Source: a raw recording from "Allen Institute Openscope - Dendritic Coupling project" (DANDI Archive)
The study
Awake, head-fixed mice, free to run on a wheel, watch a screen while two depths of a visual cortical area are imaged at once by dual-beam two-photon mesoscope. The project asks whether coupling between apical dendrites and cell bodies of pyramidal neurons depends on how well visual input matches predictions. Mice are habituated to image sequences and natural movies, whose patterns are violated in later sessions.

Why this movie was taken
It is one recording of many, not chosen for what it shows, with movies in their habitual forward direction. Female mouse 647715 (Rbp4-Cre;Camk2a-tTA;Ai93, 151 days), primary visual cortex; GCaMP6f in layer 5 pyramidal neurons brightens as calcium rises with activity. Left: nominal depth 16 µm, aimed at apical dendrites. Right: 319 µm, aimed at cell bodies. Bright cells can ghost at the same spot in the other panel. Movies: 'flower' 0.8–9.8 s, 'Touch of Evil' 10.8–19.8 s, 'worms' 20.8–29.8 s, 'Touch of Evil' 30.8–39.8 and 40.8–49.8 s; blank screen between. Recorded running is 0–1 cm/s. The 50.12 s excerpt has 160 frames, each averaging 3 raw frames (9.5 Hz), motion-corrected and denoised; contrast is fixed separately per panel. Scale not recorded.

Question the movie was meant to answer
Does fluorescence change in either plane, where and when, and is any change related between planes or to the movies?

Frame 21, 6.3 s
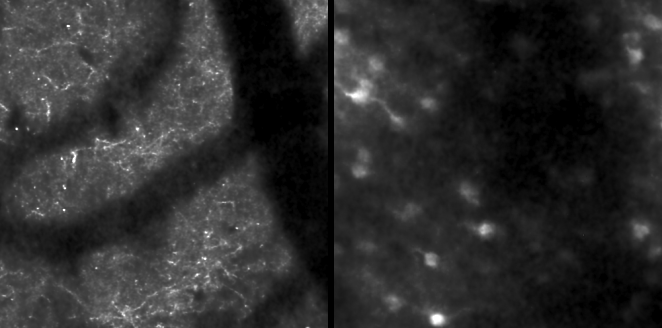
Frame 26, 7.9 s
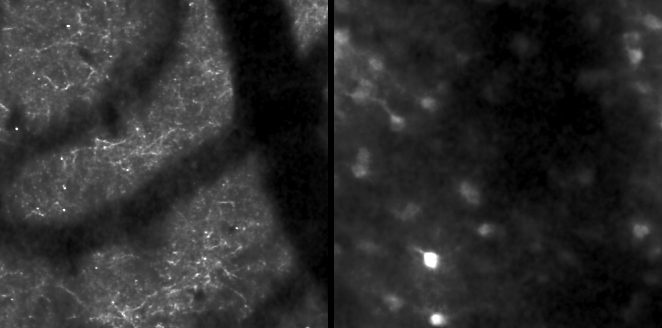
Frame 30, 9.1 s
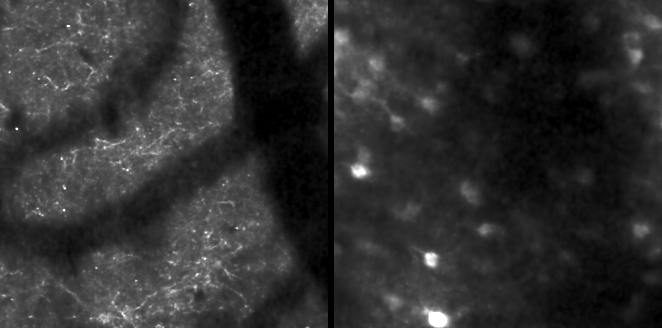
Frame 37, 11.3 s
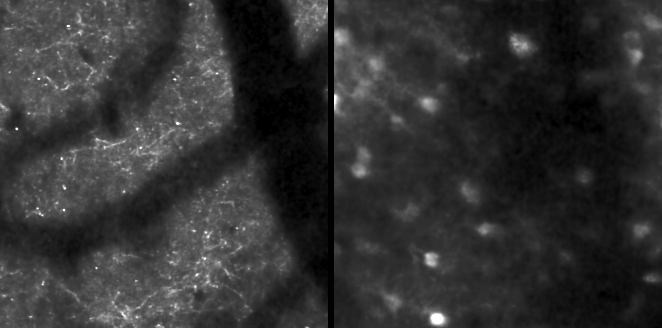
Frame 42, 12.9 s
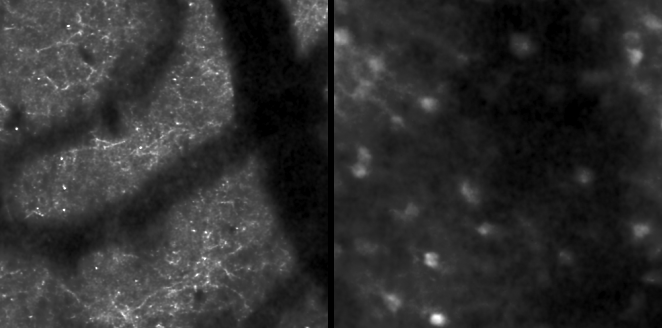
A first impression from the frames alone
The two best soma–tuft pairs share nearly the same sideways offset, in the direction the deep dendrites lean, so missing partners may reflect tilted trunks rather than uncoupling. Seen: most active deep cells with a process send it toward the upper left. These are the upper-left neuron (6.9, 31.5 s), its neighbour (9.8 s), the soma that flares at 7.9 s, the lower-right soma (25.8 s), the slanted neuron (26.5 s) and, faintly, the small upper cell (47.0–48.5 s). By eye, the lower-right soma and its segment (25.8 s), and the lower-central soma and the left-strip segment (6.3, 34.4 s), are both displaced up and left by roughly a quarter of the panel in each direction. Inference: if the trunks lean this way relative to the optical axis, strongly firing left and upper somata would have tufts outside the field. The lower-edge cell's tuft would fall near the unlabelled vessel, and parents of the lower-mesh tufts would lie beyond the lower border. That matches which events lack partners. It also suggests the upper soma at 26.5–27.1 s as parent of the bright upper-left segment. Exceptions: the round soma and branched segment at 24.9 s differ mainly sideways, and the vessel-side branches at 27.1 s do not fit. The positions are by-eye estimates and the pairs are few.

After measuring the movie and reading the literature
Tilted neurons may hide soma–tuft partners
In one mouse, two layer 5 cell bodies each lit up together with top branches about a quarter of the picture up and to the left, as if the cells lean that way, so many partners would lie out of view; yet in those same pairs 4 of 14 cell-body signals had no matching signal in the branch.

First, what could not be tested: no trunk was traced, and neither a depth stack nor the full session was available. Tilt is therefore inferred. The test it most needed here, prediction with the defining pairs held out, came out weak.

Seen. Two soma-tuft pairs fire together more than once. Pair A (frames 21-22 and 110-111) is displaced (-75,-73) px and pair B (frames 47 and 83) by (-81,-93); no circular time shift matches either. Permuting soma positions gives a map maximum at (-80,-72), p=0.03. Four days later pair A is found again at (-86,-61) with about five shared events, though about 15 px from the registered prediction, with 5.5% of labelled places doing as well.

Held out. Without A and B, the predicted place is lit in 5 of 14 events against 2.6 expected; without bursts in 2 of 10 against 0.7. In the other same-mouse movies it is 4 of 32 against 2.2 and 10 of 37 against 6.4. In each of the three movies only 1 of 23 other directions did as well. The direction is consistent, the effect small. Another mouse shows the same vector in one movie but not in a second, so specificity is unproven.

Against. Automatic process direction was null, although seven cells visibly lean up-left. Quadrant tests gave p=0.131, 0.075 and 0.048. With bursts removed, crosstalk at zero offset dominates the map. Four other candidate pairings, D-G, did not replicate. The upper soma and upper-left segment rest on one event inside the burst.

Inference. A common lean is still the best account of A and B, about 70%. Plane misregistration is disfavoured by the vessel shadow in two other sessions, but the main movie's shadow match is poor. Bursting, different cells remain a rival for the wider direction. Averaging and denoising blur timing but cannot displace an event by about 105 px; the short excerpt is the larger problem.

Missing partners. If every cell shares the offset, 41 of 62 strong deep events have tufts outside the field or over vessel and say nothing about coupling. But 11 of 21 testable events are silent, and within A and B 4 of 14 soma events lack a response in the sampled tuft segment, with one more weak; neither pair had a tuft-only event in those two movies. In the noisy third session, pair B's putative tuft peaked alone in 4 of 6 cases. So tilt may hide partners, but does not replace uncoupling.

Francioni and colleagues traced V1 layer 5 neurons and estimated 39% of somatic events missing from the tuft. What remains is a methodological caution for this field of one mouse: field-matched comparison can mistake an out-of-view tuft for a silent one.

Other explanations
1. Plane misregistration (about 10%). The deep vessel shadow does not match the surface vessel at (-78,-78): r -0.25, 0.02, 0.11, against 0.23, 0.69, 0.56 at zero. Against this rebuttal: the main movie's best match is at (120,42), so registration there is unproven.
2. Co-active different neurons, including bursts or retinotopically related cells (about 20% as the account of the field-wide direction). The frame 80-88 burst makes pairs correlate at many offsets. Pairs A and B have events outside it, but two shared events each is few.
3. Crosstalk. Present at zero offset in several movies; cannot make a shift of about 105 px.
4. Chance pairing of A or B. Time-shift tests oppose it; tuft partners were selected after viewing the movie, and the later-session spatial rank is only 0.04-0.06.
5. For silent events in unpaired cells such as (99,257) and (97,103): individual lean or an out-of-plane branch. For silent events inside pairs: small signals below detection. Pair A's missed events (67, 74, 84 units) are smaller than its transmitted ones (87-164), but pair B transmitted at 68 and missed at 81. A branch-specific failure is possible because only one segment was sampled.

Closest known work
Nearest: PMC6974354 (Francioni 2019; opened by passages): V1 layer 5 neurons traced and imaged at two planes. Same: asymmetric coupling; soma events, mainly small, absent from tuft (39% estimated). Differs: partners known by following the trunk and z-stack; no field-wide offset used in the passages read. Left as new: only the use of a shared lateral offset to judge which partners could be in view, here in one mouse.
PMC10860604 (passages): same project line, somata and dendrites not in the same neurons.
PMC10192216 (passages): predecessor data, 400 µm field, 512 px; ROI tracking across days, not parent matching.
PMC12121936 (not opened, abstract only): grouping ROIs from the same neuron.

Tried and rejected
Pixelwise correlogram with a time-shift null: inflated by the burst, replaced by position permutation. Process-direction statistics: inconclusive. Pair list: burst-dominated, main-movie p=0.131. Single-event pairs C, F and G: not identified. Pairs D-G failed to replicate. In-sample predicted-position test: partly circular, replaced by the held-out version.
Processing: averaging 3 raw frames, denoising and shrinking cannot shift one plane's event by 105 px, but they blur timing (about 0.3 s per frame), can suppress weak tuft signals and could inflate synchrony. The 50 s excerpt limits each pair to 2-6 events and is the main weakness. Contrast clipping saturates some somata, so soma amplitudes are approximate.

